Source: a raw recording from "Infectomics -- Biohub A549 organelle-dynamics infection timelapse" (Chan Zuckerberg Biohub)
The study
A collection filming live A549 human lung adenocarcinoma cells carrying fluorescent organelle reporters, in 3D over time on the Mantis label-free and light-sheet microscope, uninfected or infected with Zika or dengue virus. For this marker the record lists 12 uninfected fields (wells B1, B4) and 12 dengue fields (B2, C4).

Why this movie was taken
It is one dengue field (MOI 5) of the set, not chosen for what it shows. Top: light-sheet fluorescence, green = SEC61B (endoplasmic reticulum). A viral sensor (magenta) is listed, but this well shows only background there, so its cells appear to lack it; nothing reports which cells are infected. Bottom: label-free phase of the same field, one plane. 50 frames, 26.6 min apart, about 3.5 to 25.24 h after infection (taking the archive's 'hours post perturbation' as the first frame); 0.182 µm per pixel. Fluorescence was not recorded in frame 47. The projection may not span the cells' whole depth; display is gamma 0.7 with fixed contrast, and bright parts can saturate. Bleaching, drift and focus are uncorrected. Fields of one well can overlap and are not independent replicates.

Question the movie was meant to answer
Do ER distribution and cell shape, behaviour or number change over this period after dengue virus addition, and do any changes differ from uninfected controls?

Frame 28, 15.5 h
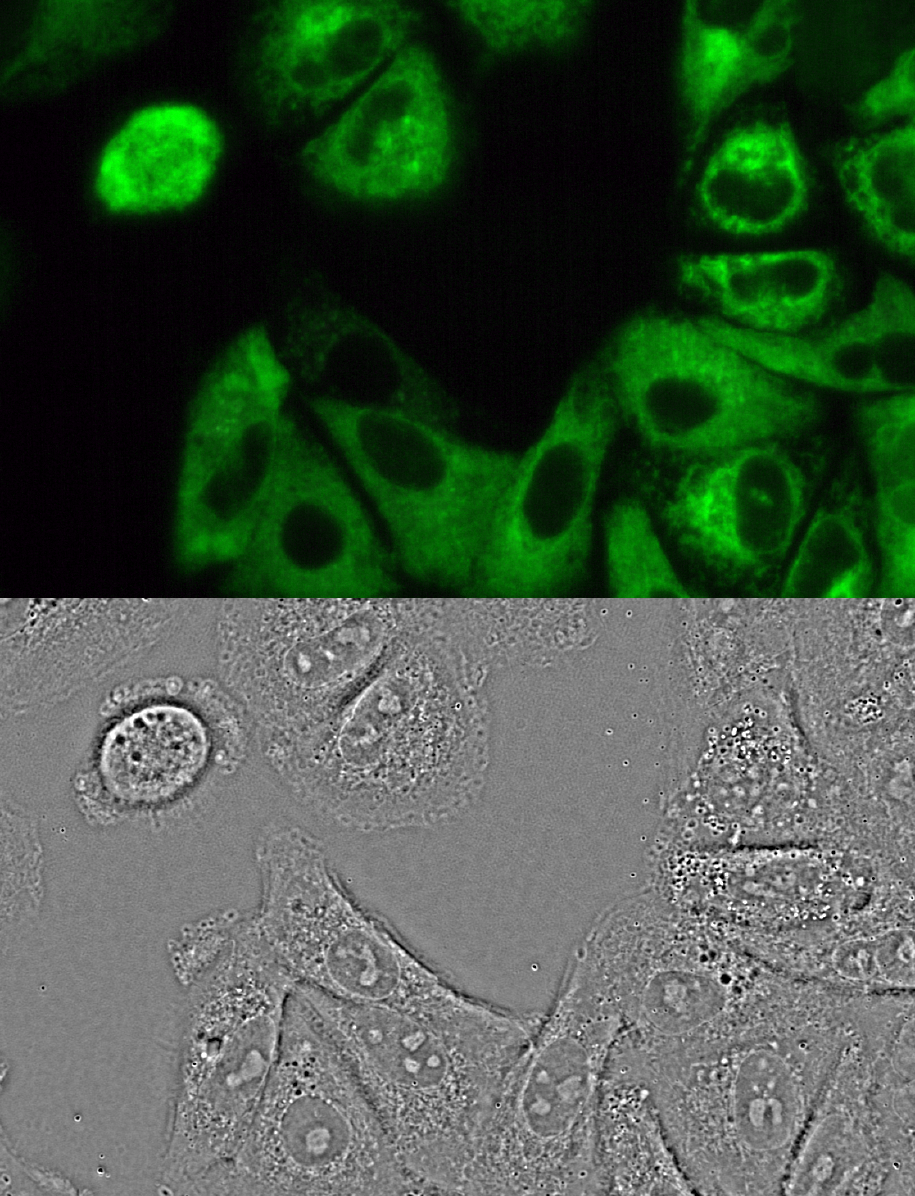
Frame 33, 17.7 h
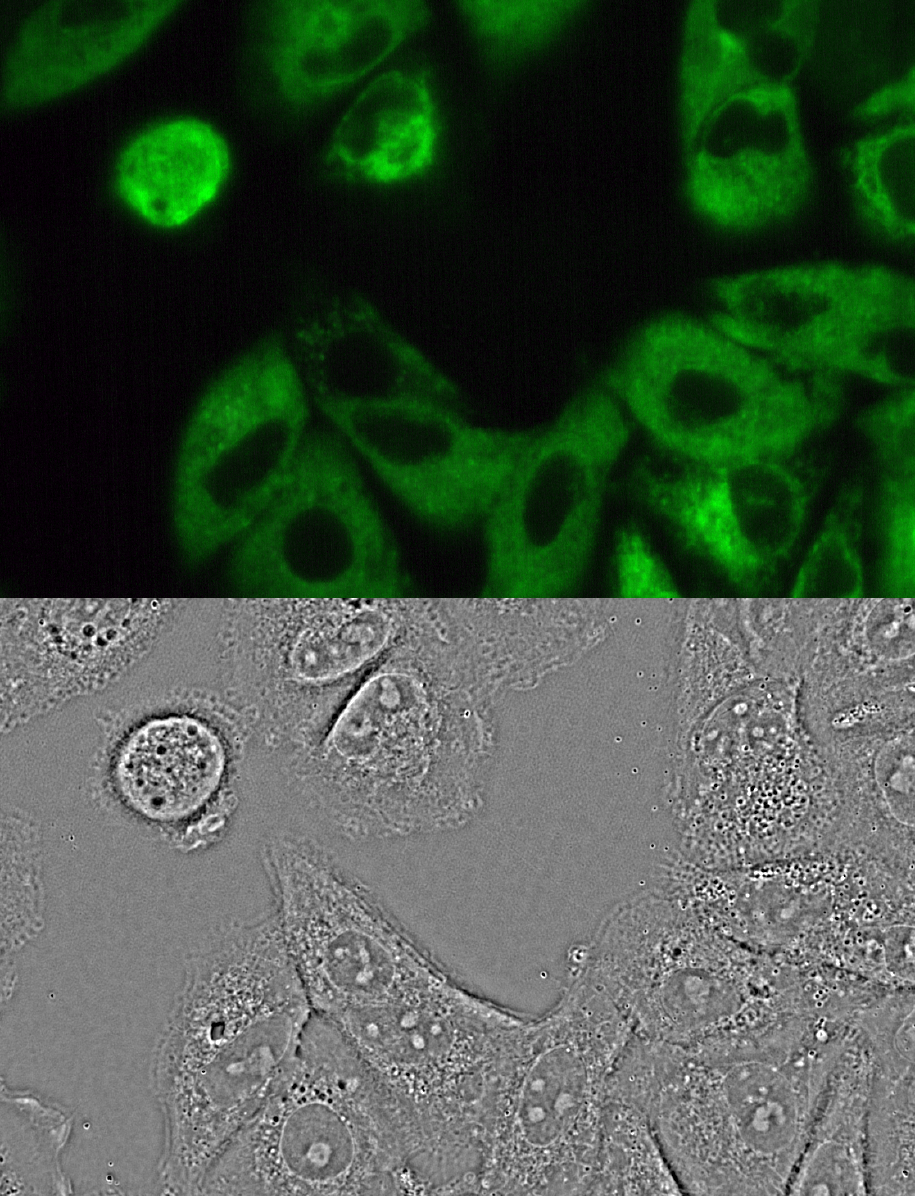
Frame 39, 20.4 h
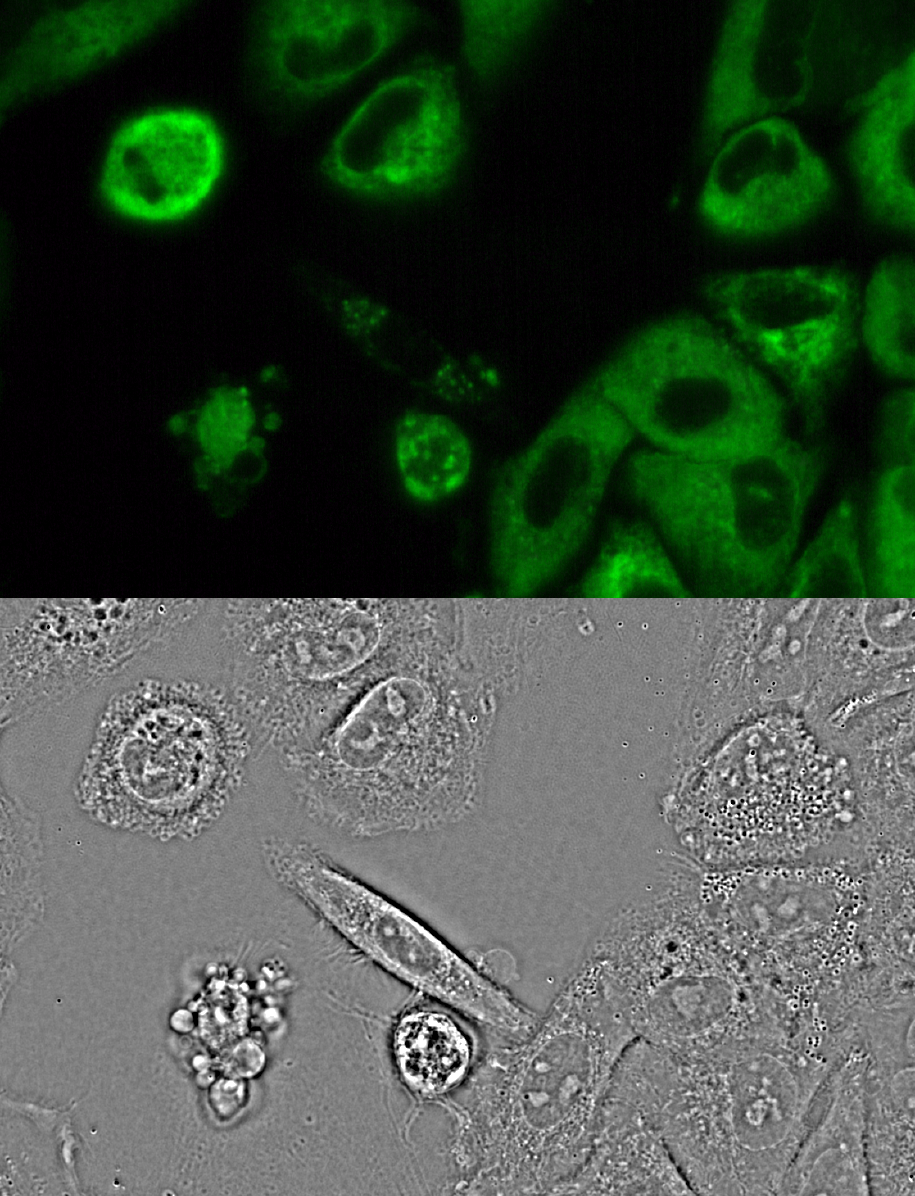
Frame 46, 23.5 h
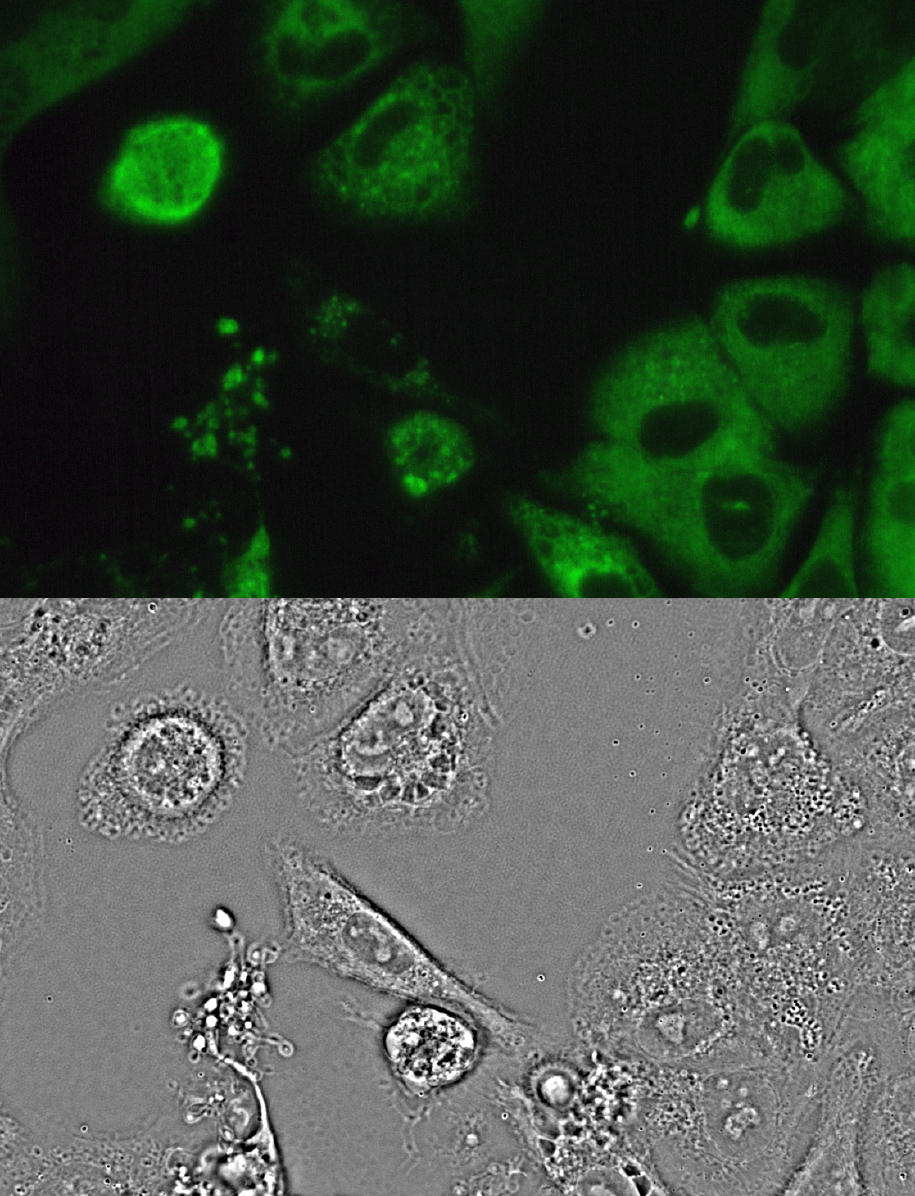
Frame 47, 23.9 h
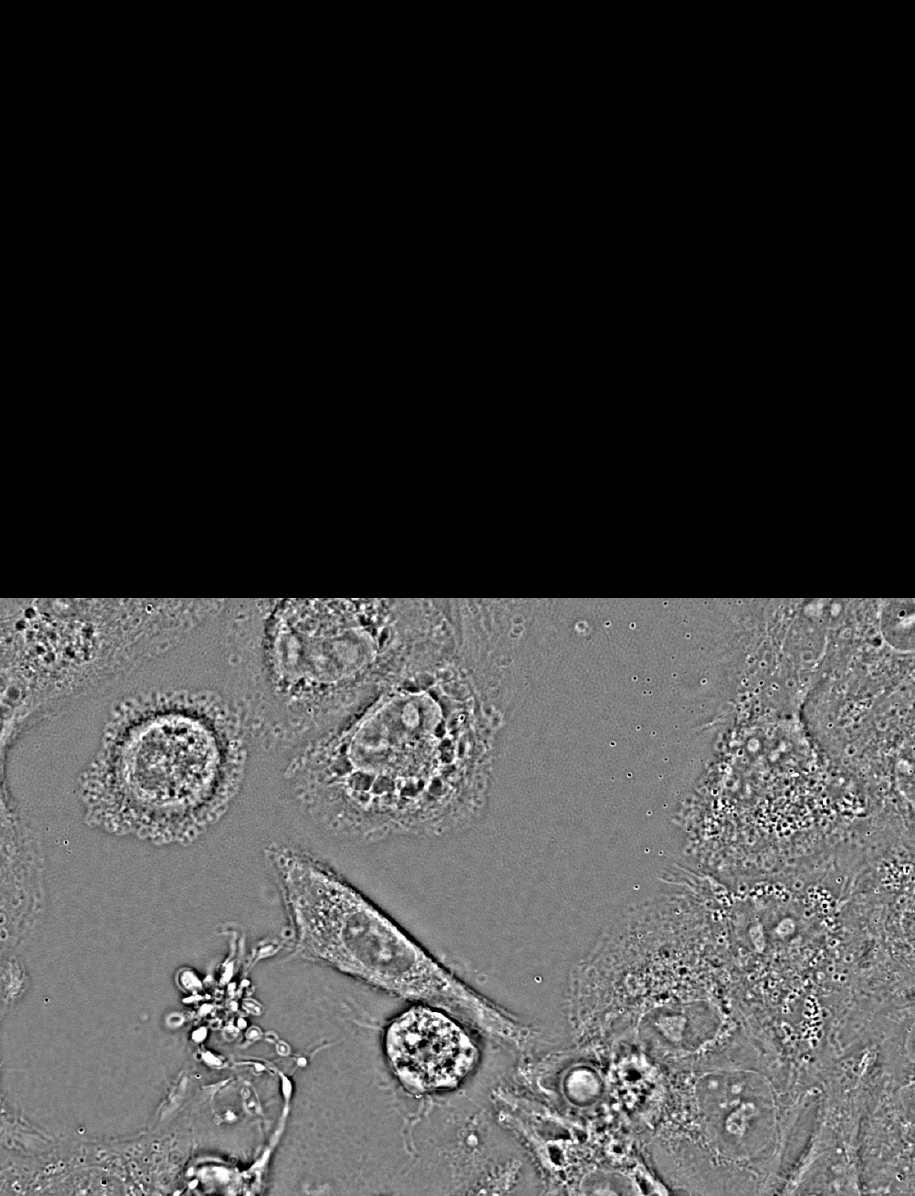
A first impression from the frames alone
Death appears to spread outward from one cell to neighbours on both sides after about two hours. Seen: the inner cell, which met the outer cell on one side and the right-hand cluster's outermost cell on the other, is blebbing at 18.6 h. The outer cell is a blebbing remnant by 20.4 h and the right-hand outermost cell by 20.8 h, one interval apart, and the latter had even ER just before. The dim-ER cell, also a neighbour, survives. Inference: contact-dependent or short-range spread (death ligands, local virus transfer, loss of tension or survival signals) would give a similar delay on both sides. Shared infection time or lineage could do the same. The notes record clustering but not this hub-like geometry.

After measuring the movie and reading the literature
Clustered deaths in one field, spread not shown
In one dengue-exposed field a cell died and two cells beside or near it died about two hours later, but in four other dengue fields cells near a dying cell died soon afterwards about as often (5 of 50) as cells farther away (41 of 449), so spread is not shown.

What the claim of spread needs and lacks: no channel reports infection, caspase activity or death ligands, nothing was blocked, and lineage before 3.5 h is unseen. Cause is untested. The one spatial test possible here came out against spread in the other fields.

Seen: a small group of dengue-exposed lung cells loses several members quickly. The inner cell is flat at frame 34 and blebbing at 35; the outer cell is a blebbing remnant at 39, the right-hand cell at 40. Delays are about 1.8 and 2.2 h. Single-plane phase and projected ER agree, so the projection did not create the deaths.

The hub needs correction. The inner cell broadly borders the dim-ER cell, the lower round-nucleus cell and the right-hand cell; it reaches the outer cell at most at a point. The lower cell, not mentioned by the first reader, vanishes in the interval when the outer cell dies. Its fate is undecided: one remnant is visible, with less ER signal than both cells had, but frame edge and projection depth could explain that. Of three broad neighbours one surely died, one is undecided, and the nearest lived.

I marked nuclei and first-blebbing frames by hand in five of twelve dengue fields and shuffled fates among positions. In the main field, pairs dying within 33 µm and five frames numbered 4 against 0.83 expected (p=0.004), or 2 against 0.4 (p=0.03) without the lower cell; but the field was chosen for that appearance. In the other four (100 cells, 30 deaths) there were 6 against 6.3 (p=0.61). Near a death, 5 of 50 cells died in the next five frames, against 41 of 449 farther away.

Against my reading: with the main field included, the figures are 8 of 57 against 43 of 511, and 10 pairs against 7.1 (p=0.15), which lean towards spread without reaching significance; B2_002000 also leans that way at 25 µm (p=0.09). Power was 84% for a 40% contagion but 39% for 20%, so weak spread is not excluded.

Inference: deaths begin in these hours across a probably infected population (MOI 5), and some fall side by side by chance or shared state, which I cannot separate. Mechanical loss of support or a death ligand remain possible and untested.

The single control opened showed no blebbing in 16 sampled frames and cannot test spread. The record has no paper. The nearest opened paper, apoptosis-induced apoptosis through TNF (PMC3779319), covers the general idea. What remains is one clustered sequence in one field: real deaths, spread not shown.

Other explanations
1) Shared cell state, infection time or lineage in a small colony (about 35%, inside the 83%). For: compact left cluster from frame 1; sister-fate similarity is established (PMC6299096). Against: the right-hand cell belonged to another cluster and made contact only by about frames 12-16. Untested: no lineage or infection record.
2) Mechanical loss of attachment or tension after the inner cell rounded (about 8%). For: rounding left a bare gap; outer and lower cells vanished in the same interval, when the dim cell turned spindle-shaped. Against: neighbours stayed flat over 1.3 h; the dim cell lost its neighbours and lived; gap-edge cells in other fields survived. Untested.
3) Death ligand or other short-range signal (about 5%). For: neighbour deaths 1.8-2.2 h later. Against: no excess in the other four fields; nearest cell spared. Untested.
4) Local virus transfer (about 2%). Against: 2 h seems too short for a new infection cycle (established knowledge); earlier transfer between living cells is not excluded. Untested.
5) Imaging artefact (about 2%): both channels agree over many frames.

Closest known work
Nearest opened: PMC3779319 (passages): apoptotic cells induce further apoptosis through TNF/Eiger-JNK in fly discs, and TNF helps cohort death in mouse hair follicle. Same: one death promoting others. Differs: strong experimental induction, tissue, no virus. Left as new here: only one clustered sequence in one dengue field, with no demonstrated cause.
PMC11947162 (opened at passages): ferroptosis spreads through membrane contacts. Same: contact-dependent spread. Differs: lytic, optogenetically triggered; the deaths here bleb like apoptosis (inferred, no caspase reporter).
PMC6299096 (opened at passages): sister cells share fates under cisplatin and proximity does not explain it. Supports the shared-state rival; colon cancer cells, drug.
PMC5156923 (abstract only): hepatitis C virus causes death in infected and bystander hepatoma cells.
PMC7150866 (abstract only): interferon-dependent bystander apoptosis with La Crosse virus in keratinocytes.
PMC5723329 (abstract only): connexin43 channels spread HIV toxicity to uninfected cells.
PMC7766445 (abstract only): dengue-induced autophagy delays apoptosis, which rises later. No paper mapping dengue death times against neighbour contact was found in 8 searches.

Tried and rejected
Debris area from phase variance: rises late in the main movie and in three of four other dengue fields but responds to texture and cannot localise deaths; not used. ER integral to decide whether the left remnant holds one or two cells: not decisive, as the lower cell is cut by the frame edge and the projection may miss depth. First script failed on a missing module. In C4_000000 two adjacent cells without sensor signal died at frames 42 and 48, a possible slower sequence; that field has 0 pairs within 5 frames against 0.67 expected, and 1 pair at 1-6 frames against 0.77. A window of 1-6 frames over all five fields gives 9 pairs against 7.2, p=0.27.

